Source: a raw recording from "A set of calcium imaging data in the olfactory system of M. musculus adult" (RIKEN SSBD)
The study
The authors use in vivo two-photon GCaMP imaging at several stages of the adult mouse olfactory system, from sensory neurons to mitral/tufted cells, to compare activity during nasal airflow and during odors at several dilutions.

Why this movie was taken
It is one trial of a concentration series (octylamine and 'Pna' at several dilutions, plus blanks) in a tracheotomized mouse under artificial sniffing, one cycle per 0.6 s (inferred). Here the odor is 'Pna' (probably phenethylamine) 1:300, read from the file label. GCaMP3 reports calcium in mitral/tufted cells, inferred to be dendrites in glomeruli. Both panels show the same 509 x 24 µm strip. Top, gray: fluorescence, lightly smoothed. Bottom: dF/F against the mean of 48-53 s, blurred by 4 µm (black no change; red, yellow, white increasing; blue, cyan decreasing). Frames are 0.106 s apart, each the mean of 3 scans, from 48.0 to 69.8 s of a 73 s recording. Odor onset is not recorded; about 55 s is inferred from other trials and unconfirmed here. Motion and bleaching are not corrected, and detector offset is not subtracted.

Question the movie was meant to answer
Does mitral/tufted calcium change during the trial with this odor dilution and, if so, where, when and in which direction?

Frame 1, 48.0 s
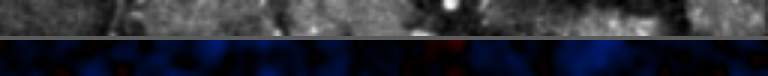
The mitral and tufted cells of the olfactory bulb, which carry odor information to the cortex, are at or slightly below their pre-odor calcium level. GCaMP3 fills what are probably their dendritic tufts, seen as broad, textured patches that likely belong to several neighboring glomeruli. The dark gaps between them are probably vessels and unlabeled periglomerular cells, and the compact bright body in one gap could be a tufted cell soma or a thick dendrite cut across.

In each glomerulus, axons of sensory neurons sharing one receptor release glutamate onto these tufts, while local interneurons inhibit them, so odor can raise or lower calcium. The artificial sniff draws air through the nose every 0.6 s, and in other work airflow alone can drive sensory neurons and entrain mitral/tufted firing. If Pna is phenethylamine, a few trace-amine receptor glomeruli may be especially sensitive; whether any lie in this strip is unknown.

Most patches now sit faintly below the 48-53 s mean, most clearly in the one beside the brightest tuft, with only weak positive specks near the bright body. This frame lies within that baseline, so the small deficit may be a sniff-cycle trough, spontaneous fluctuation or noise, and is not evidence of odor inhibition.

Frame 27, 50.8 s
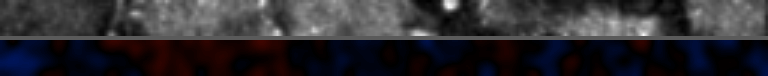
The mitral and tufted cells of most patches are pulsing about every 0.6 s, the period of the artificial sniff. In the brightest tuft calcium peaks near 48.2, 48.7, 49.4, 50.0 and 50.5 s and swings by about 10% from peak to trough; the patch across the gap follows it closely, and the glomerulus beside the dim one peaks about 0.1 s later. This is probably airflow-driven input: in other work, bulb output neurons lock to the sniff without odor, partly because sensory neurons may sense airflow mechanically (PMC7378796). Sniff timing was not recorded here, so the match rests on the period. The staggered peaks, and lateral shifts well under 1 µm, argue against tissue movement as the sole cause.

The dim glomerulus at the other end fired one much larger pulse, rising 12% at 48.3 s, almost 7 s before the inferred odor onset, and fading by about 48.7 s. It was strongest in the outer part and stopped at the bordering gap, while other patches made only their ordinary small pulse. Sister cells probably burst together through shared sensory input, gap junctions or glutamate spillover, which the frames cannot separate. The earlier deficit beside the brightest tuft was a trough of this rhythm, not inhibition. An odor response must stand out from these pulses.

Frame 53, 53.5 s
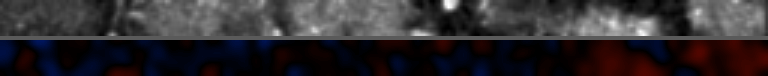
The mitral and tufted cells are still in their resting regime, and that regime is a steady sniff-period rhythm rather than irregular wavering. The brightest tuft peaks near 51.2, 51.7, 52.4, 53.0 and 53.5 s, the patch across the gap rises and falls almost with it, and the dip across most patches at 52.1 s is one shared trough. The pulses probably reflect airflow-driven sensory input to many glomeruli at once, with slightly different delays in each. No glomerulus holds a lasting change.

The dim glomerulus made a larger pulse at 53.1 s, about 6% overall and mainly at its outer edge, just after the tuft's 53.0 s peak, and is near baseline again by 53.5 s. This resembles a smaller repeat of its earlier burst, perhaps airflow drive adding to spontaneous excitability, although dF/F is noisier in such dim tissue.

The present rise in the brightest tuft and across the gap is another peak of the same rhythm, about 5%, before the inferred odor onset, so it is not evidence of an odor response.

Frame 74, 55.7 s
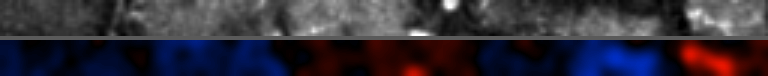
The first candidate odor response has appeared, and it is mixed in direction. A thin process about 35-40 µm long in the patch across the gap jumped by roughly 20% between 55.1 and 55.4 s, sagged at 55.6 s and is rising again, so it pulses at the sniff period on a raised level while the surrounding neuropil rises less. This is probably one mitral or tufted dendrite firing more strongly than its neighbors. A compact process bordering the middle glomerulus began climbing more gradually from about 55.3 s, perhaps another cell's dendrite or soma.

The brightest tuft is now being suppressed. Its sniff-period pulses continued until 54.8 s, and the dip at 53.9 s was only one trough between them. The next pulse, near 55.3 s, failed to reach baseline, and calcium then sank to 11% below it. Suppression therefore begins near the inferred onset, together with the dendrite's excitation. Local interneurons could be inhibiting these cells, or sensory drive may have fallen. The glomerulus beside the dim one also missed its pulse near 55.4 s and stays about 5% low.

The dim glomerulus fired a larger burst at 54.9 s, about 10%, resembling its baseline bursts, then fell quiet. Steady landmarks argue against lateral movement, though not a small focus change.

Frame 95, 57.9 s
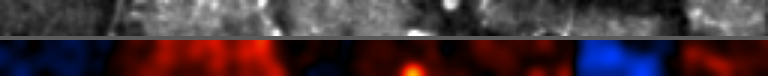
The glomeruli are now separating into sustained suppression, sustained excitation and excitation that pulses with each sniff period. In the suppressed glomerulus (the brightest tuft) calcium deepened from 11 to about 16% below baseline, and the pulses that had swung by about 10% have shrunk to a faint ripple. The patch across the gap, about 25 µm away, still pulses strongly, so neither bleaching nor whole-field movement explains this. Local interneurons are probably silencing the airflow-driven firing, though lost sensory drive would look similar.

The compact process climbed to about 30% by 56.7 s and has stayed high with a modest sniff-period ripple, suggesting continued firing in one cell. The thin dendrite peaked at 25% at 56.5 s, then pulsed at 57.1 and 57.7 s with declining peaks.

The glomerulus beside the dim one reversed its deficit and has pulsed in every cycle since: 56.0, 56.7, 57.3 and now 57.9 s, growing from 7 to 16% across its width. Sister cells are probably driven together by each air pulse. In a blank trial of the same series this glomerulus also pulsed from about 56 s, more strongly, while the tuft was not suppressed and neither the compact process nor the dendrite gained calcium; the pulsing glomerulus alone is therefore no proof of an odor response. The dim glomerulus is slightly low with weakened pulses.

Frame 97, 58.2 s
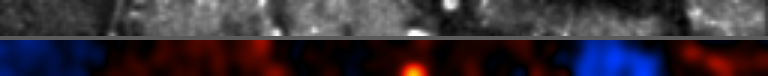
The glomerulus beside the dim one is between sniff-period pulses: its mitral and tufted dendrites lost more than half of their calcium rise in about 0.2 s, from 16 to 6%, across the whole patch. Sister cells probably stopped firing together as the sensory volley waned or local inhibition caught up; the fall itself reflects calcium clearance and GCaMP3 unbinding, so firing may have dropped faster than the signal. Calcium stays above baseline, so successive pulses ride on a raised level.

The compact process bordering the middle glomerulus stayed high meanwhile, dipping briefly and returning to about 30%. That supports continued firing, although a soma or thick dendrite could also clear calcium more slowly. Its steadiness also argues against a focus shift causing the neighboring fall.

The suppressed glomerulus shows no recovery, about 17% below baseline, so its inhibition or loss of drive spans the other glomerulus's pulses. The dim glomerulus is slightly lower. The thin dendrite fell to its own trough at 58.1 s and is already turning up, ahead of the pulsing glomerulus.

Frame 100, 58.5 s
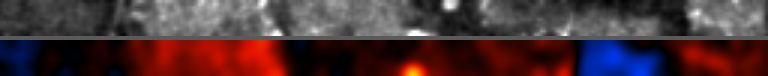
The mitral and tufted cells of the glomerulus beside the dim one are firing their fifth pulse in as many cycles: calcium reached a trough at 58.3 s, then rose across the whole patch to about 19% within 0.2 s and stopped sharply at the gap bordering the middle glomerulus. The peaks at 56.0, 56.7, 57.3, 57.9 and 58.5 s are about 0.6 s apart, so the firing follows the artificial sniff period closely, each air pulse probably delivering a fresh volley of sensory input to sister cells. Sniff timing itself was not recorded. The pulses have grown each time, as if drive or excitability were building.

The middle glomerulus stays near baseline, so the strong drive is not shared by all glomeruli. The dim glomerulus loses part of its slight deficit, mostly in its inner half, perhaps through weak drive in the same cycle. The thin dendrite peaked at 58.4 s and is already fading; it leads the pulsing glomerulus by about 0.15 s in cycle after cycle, a different position in the same sniff, so a common brightness change cannot explain both. The suppressed glomerulus shows no comparable pulse, consistent with sustained inhibition or lost drive.

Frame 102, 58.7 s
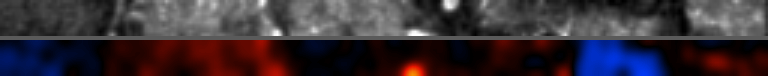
The mitral and tufted cells of the glomerulus beside the dim one are falling from their 58.5 s pulse: calcium dropped across the patch from 19 to 9% by 58.7 s and remains above baseline. The edge beside the bright process peaked higher, at 25%, and fell in the same proportion, so dendrites there probably receive stronger drive rather than firing longer or clearing calcium more slowly. The repeated rise and fall fits a volley of sensory input per sniff, cut short by waning drive or feedback inhibition.

The dim glomerulus returned below baseline across most of its width, and the middle one slipped slightly, consistent with a weak trough shared in the same cycle. The thin dendrite is at its own trough. The compact process also dipped, from about 32 to 24%, as it does in each cycle, so its cell carries a sniff-period ripple on top of a sustained rise. The suppressed glomerulus is unchanged near 15-16% below baseline, so its cells do not follow the pulse at all.

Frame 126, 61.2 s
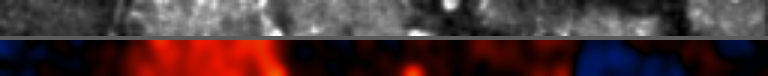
Several responses have switched within about 0.1 s, suggesting that the odor has just ended. Through 60.9 s the pattern held: the glomerulus beside the dim one pulsed each cycle, at 59.1, 59.6, 60.3 and 60.9 s, to about 10-13%, falling nearly to baseline between some pulses. The thin dendrite pulsed to about 15%, the compact process stayed near 30%, and the suppressed glomerulus stayed about 14% below baseline.

Between 61.1 and 61.2 s the suppressed glomerulus rose from 13 to 5% below baseline, its first clear recovery, as the glomerulus beside the dim one jumped across its whole width to 24%, already its largest rise. This rise comes in the expected part of the 0.6 s cycle, so sister cells still follow the sniff, but with far stronger drive or less inhibition. The compact process has fallen to 18% and the thin dendrite, last bright at 60.7 s, is back near baseline. The dim glomerulus's deficit has nearly gone.

Odor ending could release inhibition and remove excitation together, as these opposite changes suggest. Offset is unrecorded, but opposite signs in neighboring patches argue against a focus shift.

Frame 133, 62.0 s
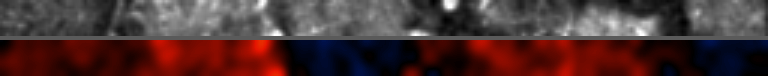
The formerly suppressed glomerulus has regained its sniff-period pulses. Its mitral and tufted dendrites made a small one at 61.3 s that stayed below baseline, sank again to about 10% below at 61.7 s, then rose to 10% above by 62.0 s. Two rises about 0.6 s apart suggest that airflow-driven input is reaching these cells again, either because local interneurons released them or because excitatory drive returned; post-inhibitory rebound could enlarge the second. The middle glomerulus and the patch across the gap sit slightly below baseline, which argues against a uniform brightness or focus change.

The glomerulus beside the dim one meanwhile completed its strongest burst, peaking near 50% at 61.4-61.5 s, on the sniff-period schedule, then falling to about 16%, where it paused at 62.0 s for the next cycle. A burst at the same time also occurs in octylamine 1:900 and 1:2700 trials but not in a blank, so it is probably an off-response, perhaps release from odor-evoked inhibition.

The compact process re-brightened at 61.3 s, then weakened to near baseline, consistent with ended excitation. The dim glomerulus pulsed at 61.4 and 62.0 s, its first clear pulses since the odor period began.

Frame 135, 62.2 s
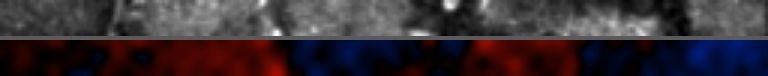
The formerly suppressed glomerulus is at the trough after its 62.0 s pulse: across its brightest tuft, mitral and tufted dendrites lost their calcium rise between 62.0 and 62.2 s and sit slightly below baseline. A fall this quick follows every sniff-period pulse in this tissue, so it probably marks the end of one air-driven volley rather than renewed odor inhibition. This trough is far shallower than the steady 14-16% deficit seen during suppression. The adjacent neuropil toward the bright body still holds a rise of about 7%, with a fairly sharp boundary between them, so the two may belong to separate glomeruli or to cell groups with different input.

The patch across the gap, where the thin dendrite had been active, sank to about 7% below baseline with only a weak pulse near 62.0 s, so its earlier excitation has ended, possibly with local inhibition or depleted drive following. The glomerulus beside the dim one keeps a fading rise of about 8%, and the dim one returned to near baseline in the same trough. The middle glomerulus stayed slightly low.

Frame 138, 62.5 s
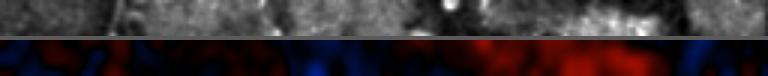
The mitral and tufted cells of the formerly suppressed glomerulus are pulsing again, more strongly than adjacent neuropil. Calcium in the brightest tuft was slightly below baseline at 62.3 s, crossed it at 62.4 s and reached 11% above by 62.5 s. With the rises at 61.3 and 62.0 s, this is the third pulse about 0.6 s apart, so the cells have resumed the rhythm they had before suppression. Airflow-driven input has probably returned as inhibition ended. The pulses now exceed most baseline ones, which could reflect rebound excitability.

The neuropil toward the bright body stayed raised throughout, with its own weaker pulses, and now joins the tuft in one continuous rise, which weakens my earlier suggestion that they belong to separate glomeruli.

The glomerulus beside the dim one lost most of its remaining rise by 62.3 s and is near baseline, so its strong drive has waned. The patch across the gap climbed only from about 7% to 2% below baseline in the same cycle, while the middle glomerulus stayed slightly low, arguing against a uniform brightness change.

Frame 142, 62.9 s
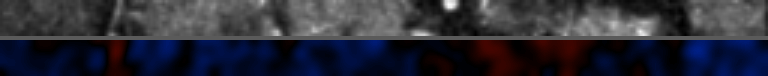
The formerly suppressed glomerulus is in the trough after its latest pulse: calcium in the brightest tuft held until about 62.6 s, fell through 62.7 s and is now just below baseline. Its pulses again rise and fall once per sniff period, which fits a brief volley of input each cycle, cut short by waning drive or feedback inhibition, and gives no sign that the suppression is returning. The neuropil toward the bright body keeps a weaker, fading rise of about 4%. That repeated difference between pulses revives the idea of two glomeruli or separately driven cell groups, although slower calcium clearance there would look similar.

The glomerulus beside the dim one made a faint pulse at 62.6 s, about 4%, one cycle after its 62.0 s shoulder, so it still receives weak drive. It then slipped below baseline, as did the dim glomerulus; the patch across the gap is again about 7% low and the middle glomerulus stayed low. This broad dip is mostly a shared trough, but a thin process between the dim glomerulus and its neighbor stayed slightly raised, so the loss was not uniform.

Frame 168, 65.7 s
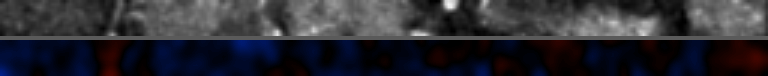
The mitral and tufted cells are settling back into their resting, sniff-period rhythm. The formerly suppressed glomerulus pulsed in every cycle, near 63.1, 63.7, 64.3, 64.9 and 65.6 s, with peaks shrinking from 10 to about 4% above baseline, close to their size before suppression. Its low values at 64.7 and 65.2 s are troughs between pulses. The excess that followed suppression has therefore decayed over about 2 s, as rebound excitability or extra drive waned, leaving probable airflow-driven input. The neuropil toward the bright body lost its raised level over the same period.

The glomerulus beside the dim one has only small pulses on a level about 5% low, as would be expected if its strong drive has ended. Lingering inhibition, bleaching or baseline drift could produce the deficit. The deeper dip across most patches at 64.7 s is a shared trough.

The patch across the gap, low until about 64.7 s, is recovering: its pulses rose to 4 and 6% at 64.9 and 65.6 s, strongest in its outer part, without the earlier thin dendrite standing out. This fits returning airflow-driven or spontaneous firing, not a new odor response.

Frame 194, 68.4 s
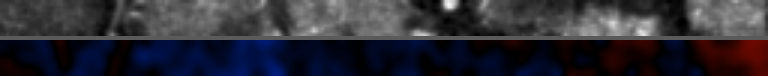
The mitral and tufted cells remain in a post-response, sniff-period rhythm, with the largest positive pulses now in the patch across the gap from the brightest tuft. Calcium in its outer part peaks near 66.1, 66.7, 67.3 and 67.9 s and again now, at about 7-10%, with troughs near baseline; the fall at 67.0 s is one of these troughs. The breadth of the pulses suggests shared airflow-driven input to sister cells, rather than the lone thin dendrite active earlier. Their peaks have crept up since 65 s, as if excitability or the baseline were still recovering; a slow drift cannot be excluded.

The formerly suppressed glomerulus pulses in the same cycles, from roughly 8% below baseline to 1-2% above. Its swing is as large as before suppression, so lasting suppression has not returned, although its average level is a few percent low. The widespread 67.0 s dip was a shared sniff-period trough.

The glomerulus beside the dim one nears baseline only at its small peaks, as at 67.5 s, and sits about 5% low otherwise, as expected if its strong drive has ended. A similar late deficit follows in the blank trial, which favors bleaching, drift or an after-effect of its own excitation over odor-specific inhibition.

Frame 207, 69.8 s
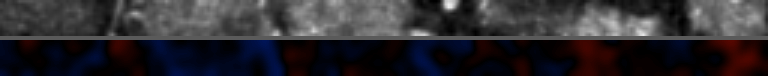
The mitral and tufted cells end the recording in their resting, sniff-period rhythm, with no sustained excitation or suppression like that seen between about 55 and 61 s. The patch across the gap from the brightest tuft has the highest peaks: about 10% at 68.5 and 69.1 s and somewhat less at 69.7 s, falling near baseline between them. The formerly suppressed glomerulus dips and recovers in the same cycles, swinging by about 10% as it did before the odor period, so these are ordinary troughs rather than renewed odor inhibition, and its airflow-driven input appears fully restored.

The dim glomerulus also pulsed at 68.6 and 69.2 s, about 3%, slightly after the other two patches. That fixed delay, present since the start, is easier to explain by different sensory or circuit delays in each glomerulus than by one tissue movement, although small focus shifts may add to the swings.

The glomerulus beside the dim one never bursts and stays a few percent low, with only small pulses. Its strong drive has gone, and bleaching, drift or lingering inhibition could explain the remainder.

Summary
Mitral and tufted cells pool sensory input in glomeruli, where sensory axons excite their dendrites and local interneurons restrain them. GCaMP3 reports the resulting calcium. Throughout, most patches pulse every 0.60 s, matching the artificial sniff, with fixed delays between glomeruli: the brightest tuft leads the dim glomerulus and its neighbor by about 0.1 s. Before odor this is probably airflow-driven input, plus larger bursts in the dim glomerulus at 48.3 and 54.9 s.

From about 55.2 s the strip diverged. A thin dendrite across the gap jumped about 20%, still pulsing, and a compact process bordering the middle glomerulus rose to about 30% and stayed there until about 61 s. The brightest tuft fell to about 15% below baseline, and its pulses, normally about 10% peak to trough, shrank to about 2%. The glomerulus beside the dim one missed a pulse, then pulsed every cycle from 56.0 s.

Near 61.1 s everything switched: excitation fell, that glomerulus burst to 50% at 61.4 s, and the tuft resumed pulsing (61.3, 62.0, 62.5 s and on), with peaks near 10% that subsided within about 2 s. By 69.8 s the resting rhythm was restored.

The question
Yes, calcium changes in both directions, from about 55.2 to 61.1 s. The tuft's suppression and the two excited processes are clear; the tuft lost its pulses while a patch about 25 µm away kept them, which argues against bleaching or movement.

Attribution to the odor is strong for some changes only. In a blank trial of this series the tuft kept pulsing and neither process gained calcium, so these are probably odor effects. The glomerulus beside the dim one pulsed in the blank too, up to 38%, so its excitation is not evidence of odor; its burst near 61.4 s had no counterpart there. Stimulus times are unrecorded and only one trial of each condition was compared. Concentration dependence for Pna cannot be judged from this dilution.

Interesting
1. Suppression erased the tuft's sniff-period pulses as well as lowering its level. It also occurs with octylamine 1:100, but not 1:900 or 1:2700. Strong odor input elsewhere may recruit inhibition that gates airflow-driven firing; lost sensory drive would look the same. I am confident of the effect, not its cause. Imaging sensory terminals in this glomerulus would separate these.

2. The glomerulus beside the dim one burst to 50% just after the presumed odor offset. Octylamine 1:900 and 1:2700 end with a smaller burst, the blank does not. It may be driven by the carrier or airflow switch and held back by odor-evoked inhibition until odor leaves. This is a guess; recording valve and sniff timing and blocking inhibition would test it.

3. The compact process rose about 28% on average here and 5% or less in the blank and the three octylamine trials, so it may belong to a cell selective for Pna. It holds a plateau with a small sniff-period ripple, whereas the glomerulus beside the dim one falls back each cycle. Tonic firing or slow clearance in a thick process could explain this. Repeats, other Pna dilutions and cell identification would tell.

